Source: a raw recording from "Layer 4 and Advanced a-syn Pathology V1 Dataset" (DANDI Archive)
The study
Alpha-synuclein preformed fibrils, which seed Lewy-like aggregates, were injected into mouse primary visual cortex (V1). Neuronal calcium was then imaged in vivo, in layer 4 at 3-6 months and in another mouse line at an advanced stage.

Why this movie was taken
It is one of many recordings collected to follow V1 activity, and was not chosen for its content. It shows live Scnn1a-Cre:GCaMP8s mouse 1001, 3 months after injection; the file does not say whether it received fibrils or was a control. Two-photon imaging shows GCaMP8s, mainly in layer 4 excitatory neurons, which brightens when they fire; aggregates are not labelled. Left: fluorescence, fixed contrast. Right: dF/F of the same field against each pixel's 30th percentile in this clip, 0% (black) to +85% (white); fine speckle is noise and embossed edges are tissue motion. The run is labelled DG, read as drifting gratings; stimulus times are not stored. Raw rate 10 Hz, 4 frames averaged, so 0.4 s per movie frame; 59.6 s excerpt (raw frames 264-863 of 1500). Frames were rigidly aligned and smoothed; bleaching was not corrected. Scale not recorded; the picture may be rotated or mirrored.

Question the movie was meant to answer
Which cells change in calcium signal during a visual stimulation run, when, and how are they distributed across the field?

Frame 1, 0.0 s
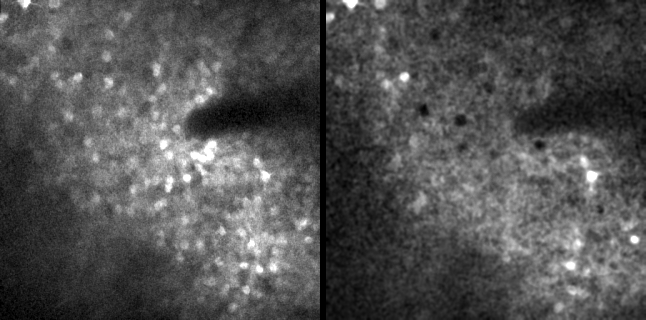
These are mainly layer 4 excitatory neurons of mouse primary visual cortex, the main stage at which visual signals from the thalamus enter cortex. Thalamic and local excitatory synapses depolarize them; when they spike, voltage-gated channels admit calcium, which GCaMP8s binds and reports as brightening. The hazy signal between the round cell bodies is neuropil, the mesh of labelled dendrites and axons, mixed with blurred light from labelled tissue above and below the plane. The cells occupy a diagonal band, interrupted by a dark, blunt-ended strip that is probably a blood vessel or its shadow. Drifting gratings should recruit differently tuned cells in turn; in other work, fibril-seeded aggregates disturb such activity (in somatosensory cortex, PMC8643497), but this mouse's treatment is unknown.

At this moment firing looks sparse over a moderately active background. A handful of scattered somata stand far above their own baselines, including one below the vessel with a short process that also appears raised. The haze is elevated by roughly 25 to 45% across the field. It is raised in proportion even over the vessel strip, so part of it must come from out of focus; it suggests shared input or ongoing network activity, though whether a grating is on is unknown. Several cells instead appear as dark discs, near or below their baselines while the surrounding neuropil is raised. The brightest cluster beside the vessel barely stands out in dF/F, so its brightness probably reflects more indicator or sustained calcium rather than a new response.

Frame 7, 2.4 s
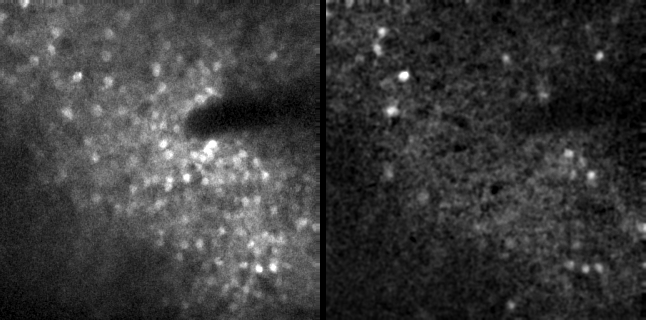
The shared drive to this layer 4 network is ebbing while different neurons take turns firing. The neuropil stays raised until about 1.6 s, then loses about half of its elevation across the field by 2.4 s, from near 40% to near 20% above baseline. That probably marks a drop in synchronous thalamic or local input, perhaps a grating ending or a change in cortical state. The dark cells lose contrast as the haze falls, suggesting they were mostly quiet cells in an active mesh.

The somata do not follow in step. The neuron below the vessel sits at the top of the display range until 2.0 s and at 2.4 s dims only about as much as the haze around it, so it is probably still spiking, although its raised process has faded. Farther from the vessel, one cell peaks at 0.4 s and is nearly gone by 2.4 s. In a nearby row of three, the first declines while its neighbours join by about 0.8 and 1.6 s. Across the vessel, one cell stays high throughout while others switch on late. Such staggered, scattered recruitment would fit differing tuning, but spontaneous firing could also produce it.

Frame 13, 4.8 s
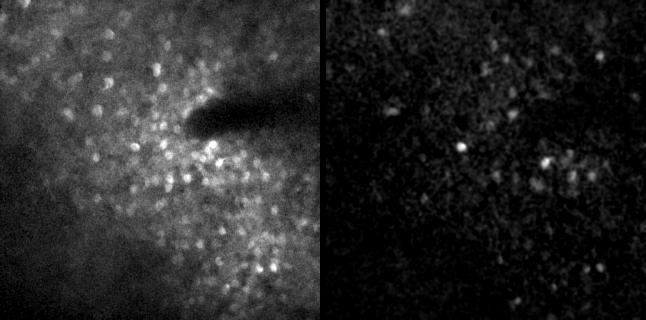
The layer 4 network gets a second, brief surge of shared input, strongest around a local group of cells, and then quiets. The neuropil brightens again at about 3.2 s, most strongly below the vessel, where several neighbouring somata peak between 3.2 and 4.0 s, including the neuron that was already active there. Neighbours firing together there probably share thalamic or recurrent input, perhaps from adjacent visual space. Somata soften slightly at 3.2 s, so a small focus shift may add to the haze. By 4.0 s the haze is more prominent around the vessel's blunt end, and by 4.8 s it is near baseline across the field.

Individual neurons still keep their own timing. The last cell of the row of three is strongest at 3.2 to 3.6 s and drops by about half, but stays raised at 4.8 s. One neuron beyond the vessel tip switches on abruptly at 4.0 s, and another below the vessel at 4.4 s. Both outlast the haze, so their firing is not simply neuropil contamination. A stimulus change or spontaneous fluctuation could explain the handover.

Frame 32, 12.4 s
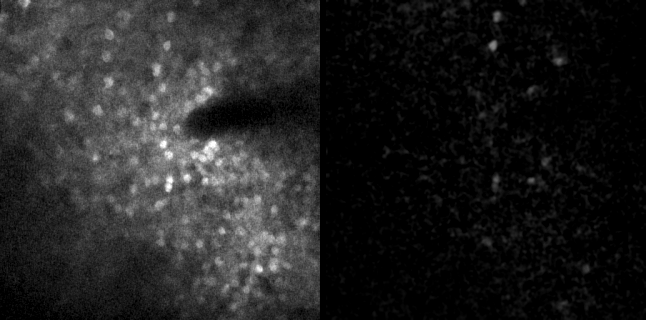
The layer 4 network settles into a low-activity stretch, with small groups of neurons firing in turn and only weak shared input. The neuropil rebounds briefly at 5.6 s, to a little over 10% above baseline, then falls away. The two neurons that switched on before 4.8 s are much dimmer by 6.0 s; the one beyond the vessel tip is nearly lost by 7.2 s, while the one below the vessel lingers faintly, as expected when spiking stops or tapers and calcium is cleared.

Firing then appears elsewhere. A lone neuron far from the vessel, one of those active at the start, fires again at 5.2 and 7.2 s, and two adjacent cells nearby at 8.8 s. From about 9.2 to 11.6 s the neuropil is raised slightly along the band with a few moderate somata, then sinks again by 12.4 s, when other cells above the vessel are active. The 7.2 s neuron becomes a dark disc at 10.0 and 11.2 s, so such discs can be responsive cells that are temporarily quiet. This probably reflects a gap between effective stimuli or a less responsive cortical state.

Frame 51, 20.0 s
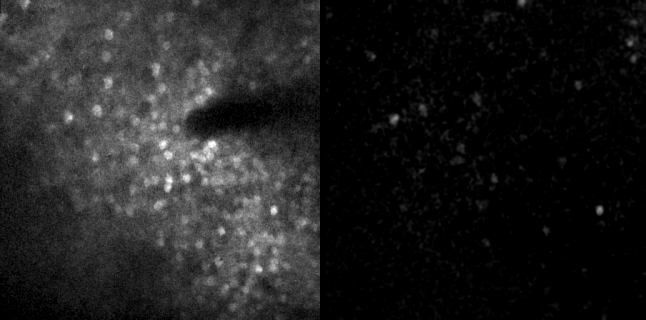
The layer 4 network stays in its quiet regime, but a few neurons now fire hard within it, and their activity does not simply track the shared input. As the cells above the vessel fade, one neuron left of the vessel tip strengthens from 13.6 s during a weak neuropil lift at about 14.0 s. By 14.8 s a loose chain extends from it toward the tip, with several moderate somata below. At 16.0 s the neuropil is near baseline, yet some of these cells remain raised, so their signal is unlikely to be haze.

The neuropil lifts weakly again, by little more than 10%, at about 16.8 to 18.0 s and briefly at 18.8 s. A neuron well below the vessel rises over this period to be the strongest cell by 18.8 s, when the one left of the tip is also high, while dark discs nearby show other cells not joining. By 20.0 s the haze is gone, the lower cell is dimming and the one left of the tip has nearly faded, as expected when calcium is cleared. Another neuron farther out from the tip has just come on in its place. This probably reflects strong drive onto selective cells, from a grating or spontaneous bursts.

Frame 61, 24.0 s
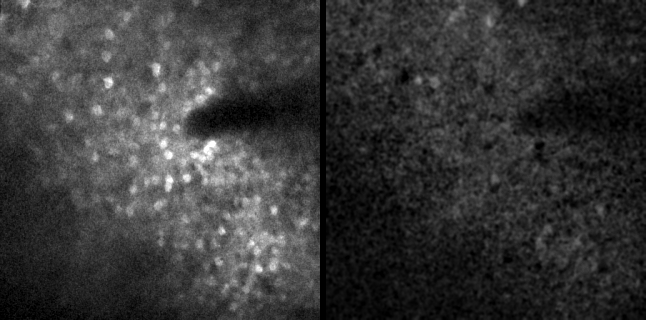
Shared input returns to the layer 4 network late in this interval, with few neurons firing strongly alongside it. Until then activity stays sparse. The outer neuron that came on at 20.0 s, left of the vessel tip, stays active and is strongest by about 21.2 s as the neuropil lifts weakly. The cell nearer the tip that had been high at 18.8 s joins it again at 22.0 s, then both decline, the first nearly gone by 23.6 s. The cell well below the vessel also lingers, so its spiking probably tapered rather than stopped at once.

Between 23.2 and 24.0 s the neuropil brightens by about 15% across the field. The vessel strip and the weakly labelled tissue beyond the band rise by a similar fraction, so part of this signal is blurred light from labelled tissue out of the plane rather than local neuropil alone. Only a few somata stand out, including an adjacent pair above the earlier two. This probably reflects distributed synaptic input that drives few cells to spike hard, from a new grating or a state change. Some dark discs, including one in the bright cluster beside the vessel, may partly reflect high baselines diluting the haze, so they need not all be silent.

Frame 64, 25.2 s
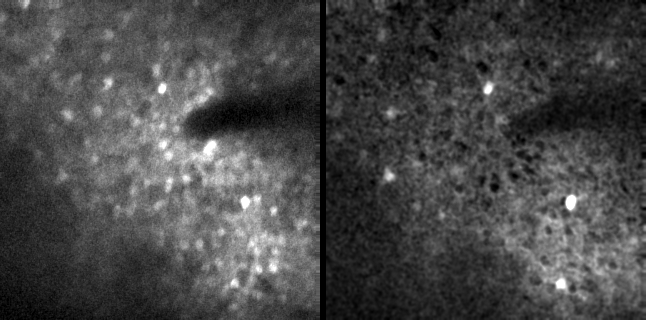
The layer 4 network moves from its quiet regime into a stronger surge of shared activity, and the surge shifts across the field as it grows. In the upper left the neuropil peaks at 24.4 s and then eases, while below the vessel it keeps climbing, from about 20% to 40% above baseline by 25.2 s. Inputs are probably most synchronous there. A new grating could cause this, but so could arousal or movement.

Neurons join this rise at different times. One member of the pair above the earlier two peaks at 24.4 s, dims by 24.8 s and is lost by 25.2 s. The far lower cell is faintly raised at 24.8 s and strong at 25.2 s, while cells nearer the vessel, one below it and one left above its tip, switch on abruptly at 25.2 s. These signals far exceed the haze, consistent with bursts of spikes in selected cells.

Many somata near the vessel tip become dark discs. Several also dim in raw fluorescence and the cells there look blurred, so a slight depth shift, perhaps from movement, probably contributes; they cannot all be read as silenced.

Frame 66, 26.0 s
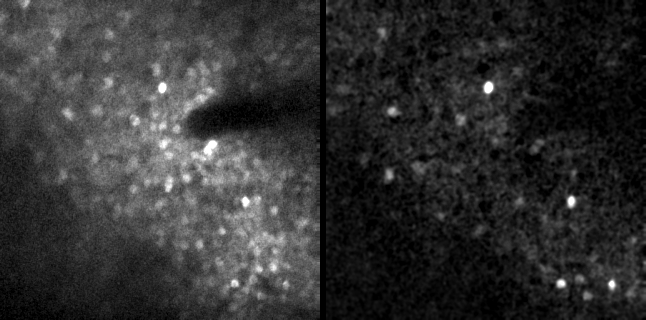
The layer 4 network's shared surge subsides abruptly, while a few selected neurons keep their calcium high. The neuropil is still raised at 25.6 s, about 40% above baseline below the vessel, then drops to little more than 10% across the band by 26.0 s. Just before this fall, several neurons near the far lower cell join it at 25.6 s. One soon fades and another remains strong, so this local group probably shares input but differs in how long its members spike. The neuron above and left of the vessel tip and the one below the vessel also outlast most of the haze, consistent with continued firing or slow clearance after strong bursts.

The dark discs near the tip mostly vanish as those somata regain contrast in raw fluorescence. This strengthens the case for a brief focus shift, which may also exaggerate the neuropil's drop. Input probably did ebb, after a grating response or a movement-related arousal burst, but its exact speed is uncertain.

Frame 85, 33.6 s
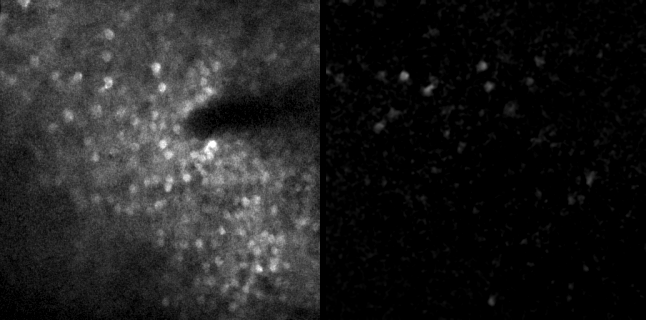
The layer 4 network touches baseline, gets another shared surge, and then returns to low activity broken by one further lift. The neuropil reaches baseline at 26.4 s and rises again by 27.2 s, mainly below the vessel, where it gains about 25%. Somata blur and darken near the tip at this moment, so tissue movement probably contributes, and a movement-linked arousal burst remains as plausible as a grating response. At 28.0 s a scattered set of cells flashes up together, and by 28.4 s the haze has collapsed to baseline.

The neuron below the vessel stays high through 28.8 s and is weak by 31.2 s. GCaMP8s halves within about 0.7 s after grating responses in V1 (PMC10060165), so its spiking probably continued and then tapered. The neuron above and left of the tip also declines, though it stays faintly raised, and the far lower group falls silent.

At 31.6 to 32.0 s the neuropil lifts by about 10 to 15% across the field, with a row of dark discs below the vessel and a few clearly active cells, before sinking to baseline by 33.2 s. Somata stay sharp, so modest shared input is the likelier source. By 33.6 s a few cells, mostly above and left of the tip, take turns weakly, suggesting sparse spontaneous or weakly driven firing.

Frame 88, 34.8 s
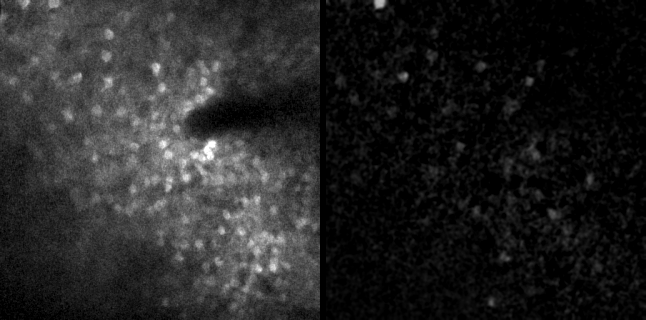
The layer 4 network begins to climb out of a low-activity state, with weak shared input returning before most neurons fire strongly. The neuropil lifts slightly above baseline at 34.0 s, mainly above and left of the vessel tip, and by 34.8 s the lift is clearer below the vessel. This probably reflects low-level synaptic drive spreading through the mesh, though a rise of only a few per cent cannot establish a travelling wave or a grating onset.

Single cells fire on their own schedules. One neuron at the far upper edge of the field appears at 34.4 s and is by far the strongest at 34.8 s, also brightening in raw fluorescence, consistent with a spike burst; slight motion at the edge could contribute. A cell left of and below the tip peaks at 34.4 s and largely fades within 0.4 s, suggesting only a short burst. Above and left of the tip, one weakly active cell persists while its neighbour fades.

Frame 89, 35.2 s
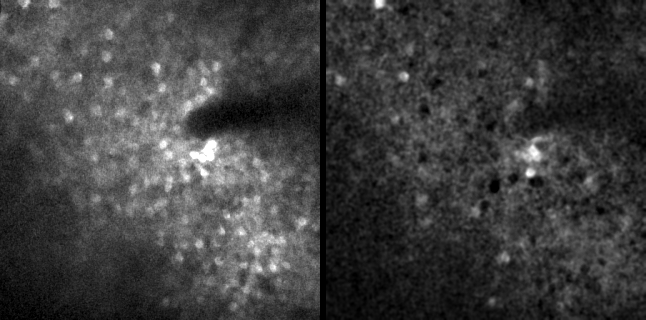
The layer 4 network enters another abrupt shared surge, and the bright cluster beside the vessel now stands out strongly for the first time in these notes. The haze rises by about 20% within 0.4 s across the labelled band, and nearly as much over the vessel and the weakly labelled tissue beyond, so labelled processes out of the plane contribute too; the weak lift at 34.8 s was probably its leading edge. Such a fast, field-wide rise suggests synchronous input, from a grating or an arousal burst.

The cluster brightens in raw fluorescence too, with a curved process along the vessel edge, possibly a dendrite, and a soma just below it appears abruptly. If this is spiking, the cluster's high baseline does not prevent it from responding. Several somata just below become dark discs, but they change little in raw fluorescence, gaining at most about a tenth, and the tissue stays sharp, unlike in the surges near 25 and 27 s. They are therefore more likely cells that do not join than cells lost from focus.

The upper-edge neuron and the one above and left of the tip stay active, so their firing preceded the surge.

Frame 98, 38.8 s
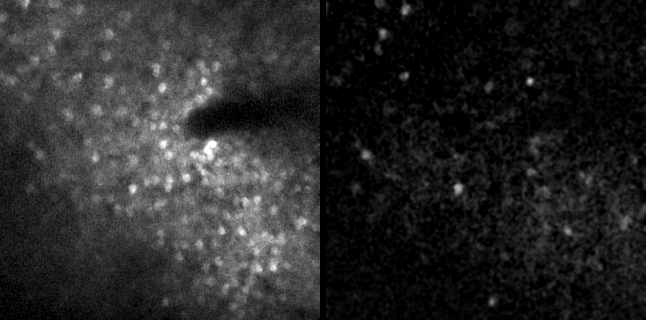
The layer 4 network holds a shared surge for more than 2 s and then winds down, while the cells firing within it hand over. The neuropil stays about 20% raised from 35.2 s, peaks near 30% at 37.6 s, strongest around and below the vessel, then falls to about 10% by 38.4 s and below that by 38.8 s, last of all below the vessel. The tissue stays sharp and most of the dark discs below the cluster fade by 36.0 s, so a brief movement cannot explain the plateau. Sustained synaptic input is more likely, from a grating or arousal.

One cluster cell is strongest at 35.6 to 36.0 s and then declines as spiking probably tapers, while the soma below it stays raised through 37.6 s; the upper-edge neuron has already faded. By 37.6 s two others fire strongly, one above the vessel and one left of and below the tip. They outlast most of the haze, dimming by 38.8 s, when a few scattered cells also remain active.

The curved process dims at 36.0 s while its cluster cell is still high, and returns with the neuropil peak at 37.6 s. It is therefore more likely labelled tissue at the vessel edge, with slight motion, than that cell's dendrite.

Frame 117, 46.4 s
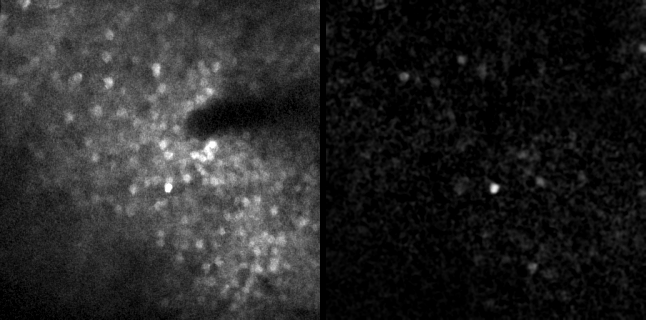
The layer 4 network falls into its deepest trough so far, rebounds weakly, and then one neuron fires hard with little company. From 39.6 to 40.8 s the neuropil sinks about 10% below its usual floor and most labelled somata dim with it, probably because synchronous input has lapsed between effective gratings or arousal has dropped. The cells that outlasted the surge fade through 40.0 to 41.2 s as their calcium clears, while a few in the far upper left take turns weakly.

At 41.6 s the haze rebounds by about 13% below the vessel but hardly at all in the upper left, with almost no soma joining. One cell at the left stays raised until 42.4 s, and by 44.0 s almost no soma stands out.

A neuron below and left of the vessel tip, to one side of the one active at 37.6 s, then switches on at 44.4 s and is strong by 44.8 s, before a faint haze returns across the field at 45.2 s. It stays bright at 46.4 s as the haze sinks, and brightens in raw fluorescence too, consistent with repeated spiking. Its near-silent neighbours suggest selective tuning or a spontaneous burst.

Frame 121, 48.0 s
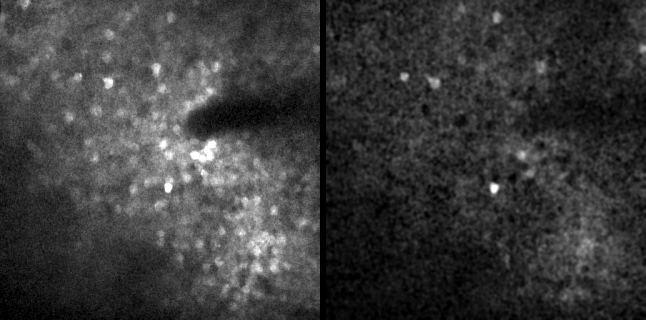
The layer 4 network stays at low activity until 47.6 s, then shared input returns abruptly. Until then, the neuron below and left of the vessel tip dims slightly but never shuts off, then strengthens at 48.0 s. GCaMP8s halves in well under a second after grating responses in V1 (PMC10060165), so more than 3 s of high signal probably means continued spiking, and near-baseline neuropil around it rules out haze as the source.

A few cells above and left of the tip fire before the surge. One peaks at 47.2 to 47.6 s and dims by 48.0 s, just as its neighbour switches on and brightens in raw fluorescence, while another near the upper edge appears at 47.6 s.

By 48.0 s the neuropil has risen about 20% across the field within 0.4 s, with a local bright patch well below the vessel, and part of the bright cluster joins. Somata stay sharp, so movement is an unlikely source; the rise fits synchronous synaptic input from a grating or arousal. The scattered dark discs are then mostly cells that have not joined.

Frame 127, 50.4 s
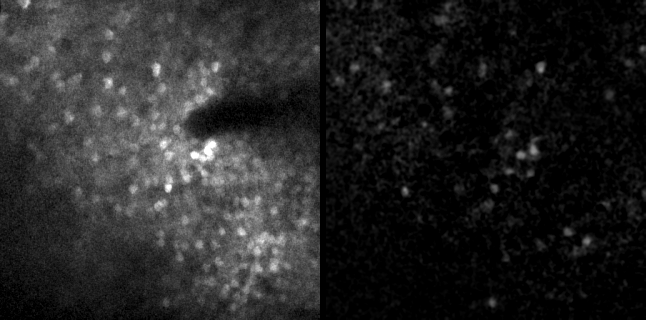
The layer 4 network sustains its shared surge for about 1.6 s while recruiting neurons in sequence, then loses it quickly. The neuropil far below the vessel weakens by 48.4 s, but the haze stays up around the tip and cluster until 49.6 s, then collapses to near baseline by 50.4 s, probably as synchronous input lapses.

The long-active neuron below and left of the tip dims steadily through this interval, just as others take over, so its burst was not simply driven by this surge. A cell above the vessel strengthens from 48.4 s, a lower-right neuron from 48.8 s and its neighbour by 49.6 s. A second cluster cell joins at 49.2 s, followed by small somata beneath it. Most outlast the haze, consistent with selective spiking and slower calcium clearance.

The curved process along the vessel edge rises and fades with the shared haze as well as with that cluster cell, so this interval does not decide whether it is a dendrite.

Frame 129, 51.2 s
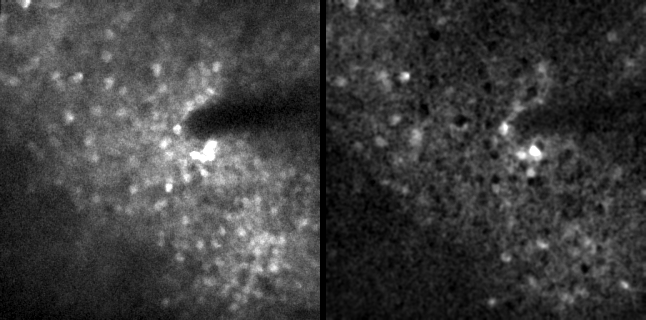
The layer 4 network enters another shared surge within a second of the last collapse, so the 50.4 s low was a short gap rather than a lasting trough. Neuropil rises by 50.8 s and to about 20% above baseline by 51.2 s across the whole field, probably as synchronous synaptic input returns with a grating or arousal.

Different neurons dominate this time. The cluster cell that was moderately active at 50.4 s becomes the strongest by 51.2 s, while a soma at the vessel tip and another far up and left switch on abruptly, consistent with spike bursts. The lower-right pair and the cell above the vessel fade instead.

Dark discs return, but somata stay as sharp as before and those discs hold or gain raw fluorescence as the haze climbs. They are therefore better read as cells that fail to join, or whose high baselines dilute the haze, than as cells lost from focus.

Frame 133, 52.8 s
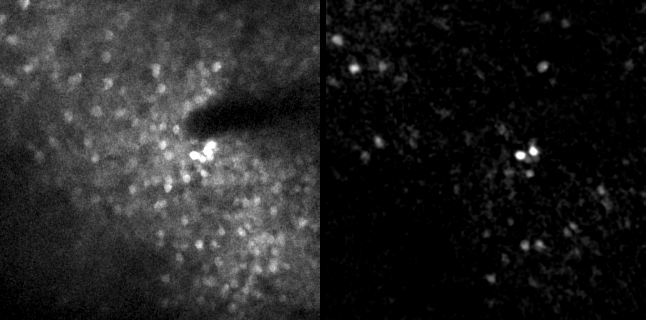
The layer 4 network's shared surge peaks and subsides within about 1.2 s, at the moment when most somata are active together, leaving a small set of neurons whose calcium stays high. Neuropil is highest at 51.6 s, about 30% above baseline and strongest below the vessel, then falls stepwise to near baseline by 52.8 s, probably as synchronous input lapses. Somata do not change sharpness as the haze drops, so the fall is unlikely to be refocusing.

A second cluster cell joins the first strongly at 51.6 s, and both remain high at 52.8 s with little haze around them, consistent with continued spiking. The soma beneath them declines after 52.0 s, while the one at the vessel tip fades almost completely. Far up and left, the 51.2 s cell hands over to two neighbours, and a cell above the vessel and a pair well below it stand out from 52.0 s before dimming. Such scattered handover fits differing tuning or spontaneous bursts.

The curved process brightens with the haze at 51.6 s and vanishes with it by 52.8 s while both cluster cells stay bright, which argues against its being a dendrite of either.

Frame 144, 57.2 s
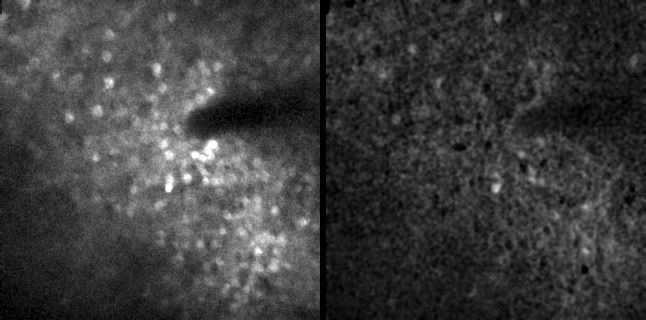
The layer 4 network drops into a short trough as the cluster neurons' firing runs down, then enters another shared surge. Neuropil is below baseline by 53.6 s, lifts weakly at 54.4 to 55.2 s, falls again, and from 56.8 s rises to nearly 20% above baseline at 57.2 s. The rise is similar over the vessel and beyond the band, so out-of-plane labelled tissue contributes, but somata stay sharp and give no sign of movement. The weak lift probably reflects modest input that failed to recruit many cells; the later rise fits stronger synchronous drive from a grating or arousal.

The two cluster cells dim over several seconds, one lingering until 56.0 s, too slow for GCaMP8s clearance alone, so spiking probably tapered. Far up and left, activity passes briefly to another cell at 54.4 s. The lower-right neuron that was active near 20 s fires again at 55.6 s. By 56.4 s the neuron below and left of the tip that was active from 44.4 s comes on again, brightening in raw fluorescence. It once more starts before the surge, so shared input cannot be its only trigger.

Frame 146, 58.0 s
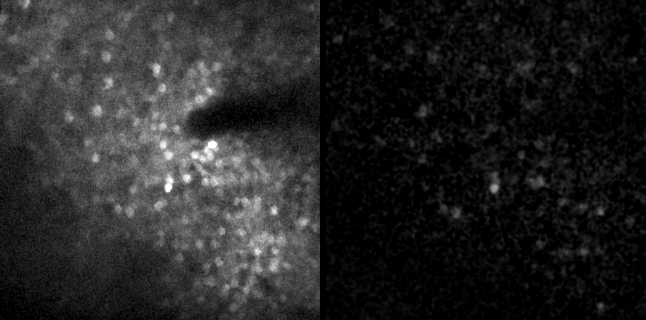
The layer 4 network loses its shared surge almost at once, leaving a few neurons with raised calcium. Neuropil remains elevated at 57.6 s, at about 17% above baseline, then falls to within a few per cent of it by 58.0 s, probably as synchronous input from a grating or arousal lapses. The weakly labelled tissue beyond the band falls by the same fraction, as expected if its faint signal is blurred light from labelled tissue, and somata keep their sharpness, so the drop is probably real.

The neuron below and left of the vessel tip stays the strongest throughout, bright in raw fluorescence, with a fainter neighbour touching it. Its signal began before the surge and outlasts it, consistent with continued spiking on selective or recurrent input. A small group beneath the cluster also stays moderately raised, while a cell farther below and left and one at the lower right emerge as the haze clears; they were faint at 57.6 s, so they were probably partly masked rather than newly recruited.

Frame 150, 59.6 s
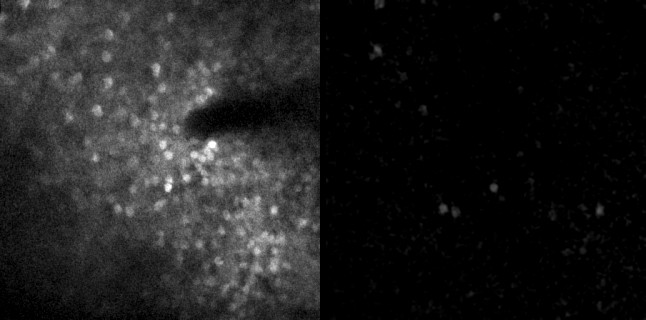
The layer 4 network sinks into another trough as the excerpt ends, while a few neurons keep firing with almost no shared input around them. Neuropil stays near baseline apart from a faint lift at the right at 58.8 s, then drops to about 4% below baseline everywhere by 59.6 s. That is no lower than several earlier troughs, so it probably reflects another lapse in synaptic drive rather than bleaching.

The neuron below and left of the vessel tip dims gradually after 57.6 s but remains raised more than 3 s after it switched on, suggesting tapering spiking. The group beneath the cluster is gone by 58.8 s, while the lower-right neuron, the one also seen at 55.6 s, strengthens until then and later dims. In the pair farther below and left, the first cell weakens as its neighbour rises to match and then exceed it. Far up and left, one cell emerges at 59.2 to 59.6 s. This sparse handover fits selective tuning or spontaneous firing; without stimulus times, the two cannot be separated.

